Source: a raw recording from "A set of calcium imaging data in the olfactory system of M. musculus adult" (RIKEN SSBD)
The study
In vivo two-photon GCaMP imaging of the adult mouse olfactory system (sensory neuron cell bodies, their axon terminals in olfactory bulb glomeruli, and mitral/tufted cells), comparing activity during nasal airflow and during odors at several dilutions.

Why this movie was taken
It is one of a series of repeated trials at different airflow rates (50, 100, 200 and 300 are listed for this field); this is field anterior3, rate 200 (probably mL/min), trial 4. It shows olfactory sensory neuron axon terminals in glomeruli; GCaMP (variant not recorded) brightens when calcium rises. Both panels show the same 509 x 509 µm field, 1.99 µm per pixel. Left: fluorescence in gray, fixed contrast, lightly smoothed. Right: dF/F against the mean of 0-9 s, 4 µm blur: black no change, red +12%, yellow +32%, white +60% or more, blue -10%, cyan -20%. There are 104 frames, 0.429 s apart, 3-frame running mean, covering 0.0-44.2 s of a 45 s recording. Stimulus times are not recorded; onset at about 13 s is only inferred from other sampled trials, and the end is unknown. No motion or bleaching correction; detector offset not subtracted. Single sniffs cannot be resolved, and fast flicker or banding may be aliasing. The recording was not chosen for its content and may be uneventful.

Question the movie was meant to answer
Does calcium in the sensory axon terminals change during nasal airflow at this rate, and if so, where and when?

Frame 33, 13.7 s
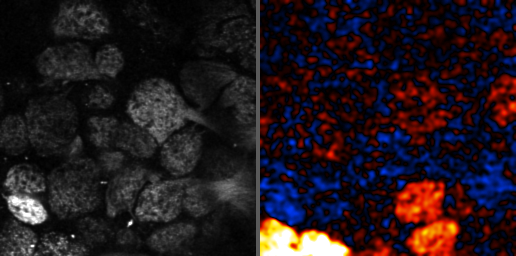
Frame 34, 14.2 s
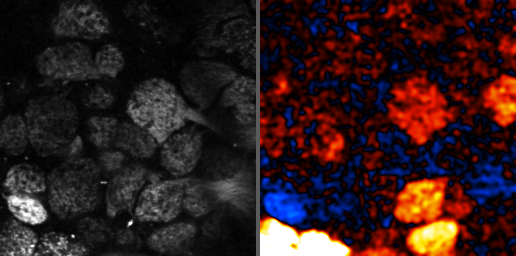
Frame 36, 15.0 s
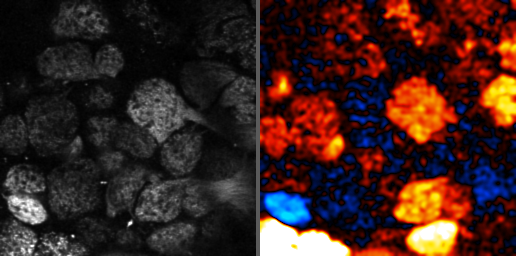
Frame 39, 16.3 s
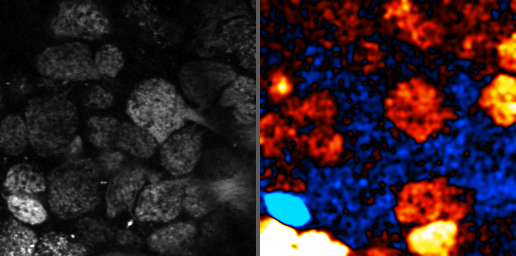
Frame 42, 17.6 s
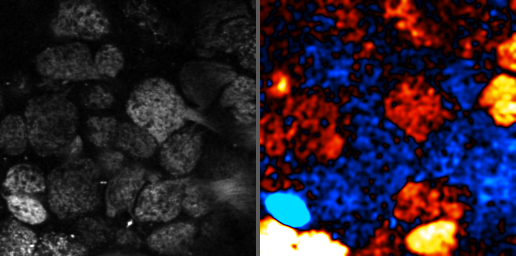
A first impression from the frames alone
The brightest glomerulus is suppressed through the airflow period and recovers only after excitation ends elsewhere. Seen: the whole glomerulus is already low at 13.7 s, within about a frame of its neighbours' rise. It passes the lower display limit by 16.3 s, reaches about 40% below baseline in raw fluorescence by about 21 s, and rejoins its surroundings near 35 s. Its touching partner stays flat, so a shared focus shift or uniform drift does not explain it. The notes report the drop in every trial examined, smaller at rate 50. Inference: high resting GCaMP here may reflect strong ongoing firing that airflow or a trace odorant silences; presynaptic inhibition is the alternative. The slow fall may be residual calcium and GCaMP draining, and the slow return may be firing resuming gradually.

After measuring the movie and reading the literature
Airflow dims one bright smell-input cluster
In all six recordings of one spot in a mouse's smell centre, nasal airflow dimmed the calcium-sensor light of the same bright nerve-ending cluster by roughly 18 to 40%, more at faster flow, but the cause was not tested.

One field of sensory axon terminals in the mouse olfactory bulb was filmed repeatedly during nasal airflow. One glomerulus at the left edge is the brightest at rest. When the inferred airflow begins, an adjacent glomerulus brightens strongly from 13.3 s, and within one to three frames the bright one starts to dim. It falls to 40% below baseline by 21 s (43% in unsaturated pixels), holds, and is back to -6% by 35 s.

This happens in 6 of 6 trials: -18 and -20% at rate 50, -25% at 100, -34 and -40% at 200, -40% at 300. The early drop is similar at all rates, and deepening beyond 200 is not shown. It is one glomerulus in one field, presumably one mouse, without a no-flow control.

The drop is not a processing product. The movie is one plane, nearly complete; temporal averaging blurs about a frame, and clipping makes the fall look smaller. Motion is under 0.7 pixel, and a simulated one-pixel shift changes the signal by 3% at most. Recovery excludes bleaching. Axial motion cannot be tested directly.

Two parts of the first reading need narrowing. The touching glomerulus is near flat in this trial but rises up to 22% at rate 300 and dips 8-11% at rate 50. And recovery does not wait for excitation to end: it begins around 23-25 s, as excited neighbours start to decay, with the strongest still well above baseline.

The cause is untested. I favour reduced tonic firing of the sensory neurons, caused in the nose by airflow or a trace volatile (about 55%). In both rate-50 trials visible excitation elsewhere collapses eight- to nine-fold while estimated drive to this glomerulus stays low. Lateral presynaptic inhibition remains plausible (about 33%): depth follows field excitation across trials, and three of six within-trial correlations have the sign it predicts. Resting brightness may be expression, since the glomerulus stays brighter than its partner even at its lowest.

The nearest paper opened, PMC6768483, reports mild dorsal suppression of sensory input with clean-air flow and pressure changes. Inhibitory odour responses in sensory terminals and decreasable basal glomerular activity are also described. What is left is the size, single-glomerulus resolution and flow grading of the drop. The likely source, Iwata and colleagues 2017, could not be read and may already plot it. I score it as a clean new case of a known kind.

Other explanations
1. Presynaptic (GABA-B or dopamine D2) lateral inhibition: about 33%. For: strong responders adjoin A; A's onset is 1-3 frames after R1; depth follows excitation across trials and 3 of 6 within-trial correlations have the right sign; the partner dips 8-11% late in both rate-50 trials. Against: A stays down at rate 50 while visible excitation collapses; the partner rises at 300 and 200 trial 3; McGann 2005, as cited in PMC7335155, finds presynaptic inhibition largely intraglomerular. Slow action or active glomeruli outside the field keep it open.

2. Arousal, cholinergic or blood-flow change: about 6%. For: brain state shapes basal glomerular activity (PMC13116878); trial 4 shows a diffuse decline and a second glomerulus (B) dips at rates 50-100. Against: in 200 trial 3 and 300, A is the only region of at least 40 px below -15%.

3. Focus shift or motion: about 4%. For: texture correlation drops to 0.81 at rate 300 and small x shifts accompany flow. Against: simulated shifts are far too small in effect; locally registered patch correlation 0.97-0.99. Axial motion cannot be tested in one plane.

4. Bleaching, clipping, averaging, display or offset: <1%.

5. pH or indicator effect in the terminals: about 1%; untestable here.

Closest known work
NEAREST OPENED: PMC6768483 (passages read): OMP-GCaMP6f sensory input under clean-air/vacuum flow changes; reports dorsal glomeruli show 'only mild response suppression', and the lateral bulb responds negatively to positive pressure change. Same: sensory terminals, flow, decreases. Differs: widefield group z-scores, not one glomerulus losing 18-40%. LEFT AS NEW: the size, single-glomerulus resolution and flow grading, in one field, unless the source paper shows them.

PMC7335155 (passages read): OMP-GCaMP3 terminals and somata; inhibitory responses more easily detected in glomeruli than cell bodies. Differs: odours.

PMC13116878 (passages read): glomerulus-specific basal activity sustained by endogenous and airflow-driven OSN firing, lowered by nasal TTX or nostril plugging; graded decreases said to be possible. Differs: Twitch-2B, mixed cell types; lowered by blocking flow, the opposite manipulation.

PMC6597857 (passages read): suppression by inhaled clean air in tufted and mitral cells, not sensory terminals.

PMC3027679 (passages read): flow rate alters rat mitral/tufted activity.

PMC5676773 (not opened, abstract only): odour inhibition of basal OSN firing in Drosophila.

Inagaki 2020, Xu 2020, Pfister 2020 (cited): titles indicate OSN/receptor inhibition or modulation; not read (a check for Xu). Wu 2017, airflow maps in the bulb (PMC6596515): not open.

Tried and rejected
Rejected as the cause: lateral motion; bleaching; clipping; offset; uniform field change (A is the only large compact negative region in the six-trial mean map and passes -15% in every trial).

Could processing produce it? The file is a single plane covering 0-44.2 of 45 s, not a projection or short excerpt. The 3-frame mean blurs timing by about a frame; spatial smoothing mixes in neighbours; clipping shrinks the drop. None makes a reversible 40% loss lasting about 20 s.

Rejected wording: 'recovers only after excitation ends elsewhere' and 'partner flat' as a general statement.

Measurements against my reading: partner dips 8-11% at rate 50; negative drive-excitation correlation in 3 of 6 trials; similar drop at 15 s at all rates; diffuse decline in trial 4. Half-max area grows 676 to 861 px at rate 300, probably from lowering a threshold beside brightening neighbours. Pre-stimulus A-R1 correlation is positive in 5 of 5 (0.40-0.86), probably shared drift.

A second glomerulus, B (row 205, column 156), rises then falls below baseline during flow at 50-100 but stays positive at 200-300; so A is not the only glomerulus that can dip. Not pursued.

The sixth movie (50 trial 2) is missing from a check (script stopped); it is in checks (last rows cut off), 17, 22 and 37. A check failed; redone as a check.

